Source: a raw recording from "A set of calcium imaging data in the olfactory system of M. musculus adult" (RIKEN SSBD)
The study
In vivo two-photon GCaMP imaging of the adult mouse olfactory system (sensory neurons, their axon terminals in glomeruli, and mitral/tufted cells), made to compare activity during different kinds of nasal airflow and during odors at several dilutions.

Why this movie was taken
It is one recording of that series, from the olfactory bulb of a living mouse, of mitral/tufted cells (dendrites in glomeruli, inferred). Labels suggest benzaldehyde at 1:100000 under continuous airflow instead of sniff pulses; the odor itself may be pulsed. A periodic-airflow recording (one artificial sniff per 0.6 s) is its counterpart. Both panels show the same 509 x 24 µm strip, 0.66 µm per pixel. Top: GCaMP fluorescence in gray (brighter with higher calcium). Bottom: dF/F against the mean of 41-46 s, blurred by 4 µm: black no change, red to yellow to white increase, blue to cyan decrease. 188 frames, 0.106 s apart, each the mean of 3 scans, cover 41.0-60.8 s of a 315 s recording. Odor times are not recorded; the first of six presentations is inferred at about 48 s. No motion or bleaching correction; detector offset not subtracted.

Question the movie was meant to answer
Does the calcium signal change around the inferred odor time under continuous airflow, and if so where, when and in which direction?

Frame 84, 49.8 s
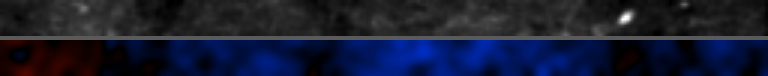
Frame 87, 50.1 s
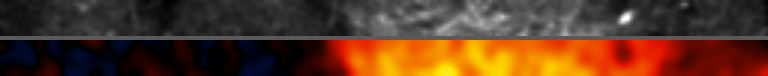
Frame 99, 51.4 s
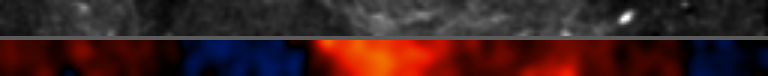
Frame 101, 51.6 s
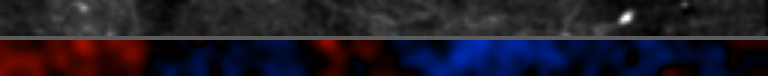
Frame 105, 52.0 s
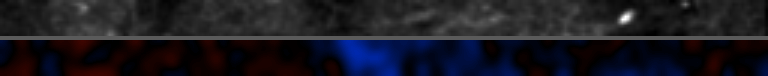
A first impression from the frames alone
The first patch loses calcium as its neighbours burst, then rebounds as they stop. Seen: the first patch falls about 12% at each of the two fibre-rich peaks and is clearly low at 50.5 s. It turns positive at 51.4-51.6 s, just as the fibres fall silent. Scattered light from the bright fibres would push it up, so the true dip may be larger. Uncorrected detector offset also makes dF/F an underestimate. Notes: this patch was also held low in the periodic-airflow recording. Inference: glomerulus-specific lateral inhibition through short-axon or periglomerular cells, with release afterwards, or a fall in its own receptor input. The opposite sign in one odor presentation, under steady flow, shows that the sign does not need sniff timing. The dip is only slightly beyond resting flicker.

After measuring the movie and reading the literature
One odor-silenced patch beside strongly activated neighbours
In one presentation, while most of a strip of mouse olfactory bulb lights up for about one second at the inferred time of an odor, one patch at its end dims and recovers as its neighbours stop; it also dims in the one sister recording, with pulsed airflow.

First, what could not be tested: five of the six presentations, receptor input to the same glomerulus, receptor block, focal depth and the flow trace are all unavailable. The claim rests on one patch and two presentations, one per airflow mode, in one field.

In the olfactory bulb an odor excites some glomeruli and can silence others. This strip appears to show both. At about 50.1 s the fibre-rich region brightens roughly threefold and peaks at 50.32 and 50.95 s. The first patch does the opposite: it dims at both peaks, returns to baseline between them and overshoots as the fibres stop. Of six regions measured, it alone falls.

The dip is clearer than the first reader thought: minima about four baseline SD down, the lowest of 16 non-overlapping windows, and r = -0.90 with the fibres, beyond all 123 comparison segments. Its size is uncertain, 14% on the colour scale and 31% on the gray one. The overshoot holds the movie's two brightest frames for the patch, but the patch was already raised by 10% just before the dip.

The dark gap brightens, the loss scales with resting brightness with no additive term, and sideways movement can change the mean by only about 2%. Against this reading, the patch's texture matches its resting template less well in the troughs, 0.832 against 0.948, and the edge of the effect is gradual. Light from neighbours could do this, but so could a depth change, which I put at about 7%. Averaging and blurring cannot invert the sign; seeing one of six presentations could mislead.

The periodic-airflow recording agrees: the 6-frame mean falls to -0.37 against -0.11 elsewhere, and the next sniff peak is the highest of the movie. I infer a glomerulus with ongoing activity, sniff-locked under periodic flow, that falls during benzaldehyde.

The proposed cause, lateral inhibition, is untested. The lag is below the 0.1 s sampling, which fits inhibition and a simultaneous loss of input equally. At rest the patch does not dip when its nearest neighbour brightens (11 frames, mean -0.007). The nearest opened paper, PMC8059884, finds suppressed mitral/tufted calcium usually accompanied by suppressed glutamate input. That the sign ignores sniff timing is possible, but the response under 'steady' flow has two peaks 0.64 s apart.

Suppressed glomeruli beside excited ones are known (PMC11908152). What remains is one patch followed under both flow modes. The source paper was not opened; the file label suggests Figures 7 and S7 use this recording. Real, familiar in kind, cause open.

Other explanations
Depth or focus change: about 7%. Cannot be measured in one plane; the reduced template match in the troughs goes against my reading, though light or signal spreading in from the second patch would also reduce it; a depth change would have to follow both peaks and occur in both recordings. Lateral motion: under 2%; shifts change the mean by at most 0.023. Additive detector droop: under 3%; zero intercept and rising gap. Multiplicative gain sag: under 3%; the gap rises, but scattered light into the gap could hide some sag. Resting flicker: under 2%. Blood or absorption change: too fast, 0.1-0.3 s (established knowledge); under 2%. Scattered light: wrong sign; subtracting the gap rise takes the mean dip from -0.16 to -0.26, an upper correction. Averaging or excerpting: 3-scan means, 4 um blur and a 41-46 s reference cannot invert the sign, and the dip is in the gray panel too; but the excerpt has one of six presentations, so chance selection of a trial is not excluded except by the sister movie. Rebound as release from inhibition, return of input, or slow drift: unresolved; the periodic movie stays near +0.09 for about 3 s afterwards.

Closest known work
Nearest opened: PMC8059884 (passages): odor suppression of glutamate and M/T calcium in glomeruli of mice; same direction and compartment; attributes most suppression to reduced drive; no paired continuous and periodic flow in the passages read. PMC11908152 (passages): suppressed M/T glomeruli beside excited ones in awake mice, suppression growing with excitation elsewhere; differs in awake breathing and concentration focus. PMC6597857 (passages): inhalation-linked M/T suppression, 9% of mitral and 2% of superficial tufted cell-odor pairs; cells, artificial inhalation. PMC13116878 (passages): basal, partly airflow-evoked glomerular activity allows odor-inhibited glomeruli. PMC7335155 (passages): mixture antagonism in sensory neurons; not single-odor suppression. Economo 2016 (PMC6474342) and Banerjee 2015 (PMC4633092): tried, not open. Inagaki 2020 (title in the reference list of PMC7335155): not opened. Left as new: one patch suppressed under both flow modes in one field, two presentations in all.

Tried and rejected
Rejected: additive droop, lateral motion, saturation, duplicate frames. Came out against or indecisive: template match falls in the troughs; no P1 dip during resting events of the second patch; P1 and fibres uncorrelated outside the burst in the main movie (r = -0.03), so no push-pull at rest; P1-fibre correlation during odor in the periodic movie is not decisive (r = -0.43, null minimum -0.37, best lag 159 ms, confounded by the sniff cycle); single-frame z in that movie is under 1, so cycle means were used. An earlier wording that the sign flips sharply at x 135-140 is withdrawn for the main movie. Could not run: other five presentations, receptor-axon imaging, GABA block, depth control, flow trace. P1 as a single glomerulus cannot be verified from a 24 um strip.

